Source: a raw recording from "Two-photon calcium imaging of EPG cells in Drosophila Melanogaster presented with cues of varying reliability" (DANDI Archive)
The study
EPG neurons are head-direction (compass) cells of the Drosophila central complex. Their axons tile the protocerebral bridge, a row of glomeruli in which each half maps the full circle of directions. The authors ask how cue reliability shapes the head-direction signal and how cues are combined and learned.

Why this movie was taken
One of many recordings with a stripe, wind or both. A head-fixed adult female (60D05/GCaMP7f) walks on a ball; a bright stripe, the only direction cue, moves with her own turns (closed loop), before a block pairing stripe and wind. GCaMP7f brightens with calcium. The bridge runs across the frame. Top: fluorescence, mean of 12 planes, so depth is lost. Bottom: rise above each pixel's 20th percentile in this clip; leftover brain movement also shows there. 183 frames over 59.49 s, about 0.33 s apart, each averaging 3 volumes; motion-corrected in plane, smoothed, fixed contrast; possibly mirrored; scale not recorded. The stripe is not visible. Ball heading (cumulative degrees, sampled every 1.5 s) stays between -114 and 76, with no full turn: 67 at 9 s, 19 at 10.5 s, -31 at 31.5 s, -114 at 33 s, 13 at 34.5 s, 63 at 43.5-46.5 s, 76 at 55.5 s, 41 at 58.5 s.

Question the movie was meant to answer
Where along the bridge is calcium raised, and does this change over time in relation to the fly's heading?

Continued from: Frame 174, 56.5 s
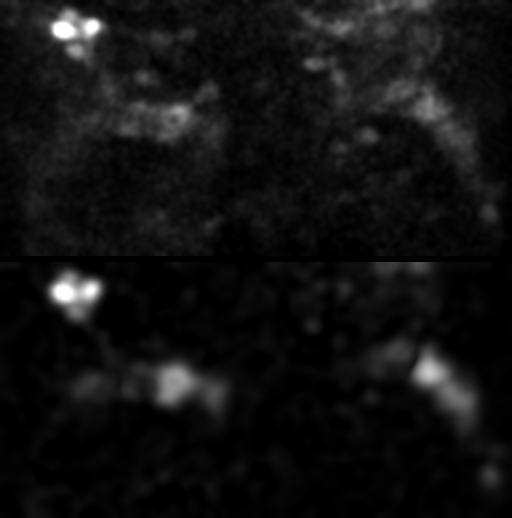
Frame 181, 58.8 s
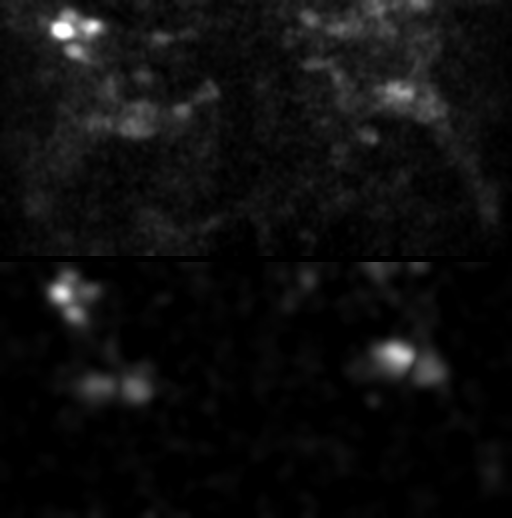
The EPG compass has stepped partway back, because the fly overshot and then partly returned: heading was 20 degrees at 57.0 s and 41 at 58.5 s. By 57.5 s calcium had cleared from the bump's leading flank, toward the midline in the half nearer the cluster and along the outer arm opposite. By 57.9 s the next glomerulus away from the midline led in the cluster half and the opposite half's inner neighbour had been recruited, so the handover was quick; the bump then nearly held until 58.5 s. Local excitation with inhibition behind it would produce such a handover between neighbours.

At 58.5 s, with heading at 41 degrees, the cluster-half peak sits about one glomerulus from its place near 76 degrees, and both halves together give about 55 degrees of bump for 35 of heading. The overshoot is thus real, but it does not exclude a gain somewhat above one. By 58.8 s both copies had moved farther the same way, so heading is probably rising again.

Two cluster cells dimmed after the bump left and a third brightened. A faint strand toward the bridge, probably their neurites, supports EPG cell bodies.

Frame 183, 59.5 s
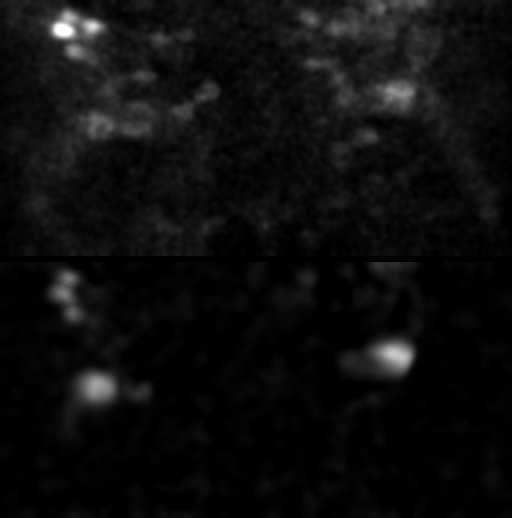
The EPG compass completes the step it was making, moving about half a glomerulus to one glomerulus more in the direction that went with rising heading. At 58.8 s two neighbouring glomeruli shared the signal in each half. By 59.2 s the one farther from the midline led in the cluster half, and the opposite half's outer glomerulus had fallen to near baseline. By 59.5 s both copies are mostly compact, with faint signal on their leading flanks, so the bump may still be advancing. The fly is probably turning, but no heading sample follows 58.5 s.

The outer glomerulus cleared within one frame while its counterpart lingered. Bridge calcium can therefore fall quickly, so some slower fading I ascribed to GCaMP7f decay may be continued weak firing at the bump's edge.

The cluster cells dimmed unequally, as expected of EPG cell bodies trailing the bump. Across the clip, the bump moved the right way for every sampled heading change of 15 degrees or more, follows heading with a correlation of about 0.97 at a delay near a third of a second, and moves about 1.4 degrees per degree turned. That delay includes GCaMP7f and frame averaging. The stripe's share in steering it remains unresolved.

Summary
EPG neurons store head direction as one bump of activity. Local excitation probably sustains it, while inhibition silences the rest. Each half of the bridge maps the full circle, so GCaMP7f shows the bump twice, and both copies shifted the same way along the row throughout.

The compass alternated between holds and quick steps of about one to two glomeruli. It rocked around one direction at first, stepped at 5.2-6.5 s, reversed by 10.5 s, then swung back and forth between 14.4 and 24.8 s. It held for about four seconds, drifted from about 29 s, and at 33.0-33.3 s ran off the ends of both maps and re-entered at the opposite ends, as a circular code should. It turned back by 34.3 s and settled by 35.3 s. After more rocking it held from 42.5 to 47.4 s, then swung repeatedly, ending at 59.5 s near its 17.3 and 51.6 s positions. Turning signals and the stripe probably drove these shifts together.

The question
Calcium was raised in one patch per half, usually nearer the midline in one and farther out in the other, and this pattern moved repeatedly with the fly's heading.

Rising heading went with movement outward in the half nearer the cell-body cluster and inward opposite, and falling heading with the reverse. All 23 changes of at least 15 degrees between successive heading samples were matched in direction. Bump and heading correlate at about 0.97 when the bump is read about 0.3 s later, a delay that includes GCaMP7f and frame averaging; misaligned in time, they do not. The clearest cases are the fall from 67 to 19 degrees (9.8-10.5 s), the fall to -114 (32.7-33.3 s), the return to 13 (33.7-34.6 s), the hold near 63 (43.5-46.5 s), and the fall from 76 to 20 (55.9-56.5 s).

The bump moved about 1.4 degrees per degree turned (roughly 1.3-1.5). Another fly with the same kind of cue gave about 1.0 by a similar measurement, so this is not a fixed property of the method, but unequal glomerulus spacing and turns between samples could inflate it. The stripe's own contribution remains unresolved.

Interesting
1. The bump dimmed while heading was nearly constant: its peaks fell by about half from 11 to 13 s, by nearly half from 25 to 28 s, and by about a third from 43 to 46.7 s, and recovered around the next movement. EPG amplitude varies with turning speed in other flies (PMC5440168), so less turning may weaken the bump; adaptation or a slight depth shift could contribute. The dimming is clear; the cause is uncertain, because amplitude correlated only weakly with bump speed (about 0.2-0.4). Test: continuous ball speed with depth-resolved imaging, stripe on and off.

2. Compact spots and a curved strand brightened around 33-34 s and faded more slowly than the bridge: the strand took about a second to halve, against one frame for the bridge tip. They may be cell bodies and neurites of EPG neurons preferring low headings, with slower calcium clearance. The brightening is clear; the identity is moderately likely. Test: depth-resolved imaging with single-cell labelling, and tuning and decay measured for each cell.

3. The bump passed through an intermediate glomerulus at 50.0-51.6 s and probably at 56.2 s, but at 16.3 and 52.3 s a sweep and a jump were indistinguishable. All steps may be sweeps at different speeds, or some may be resets by the visual cue. Uncertain. Test: faster imaging with continuous heading, in darkness and after sudden stripe jumps.

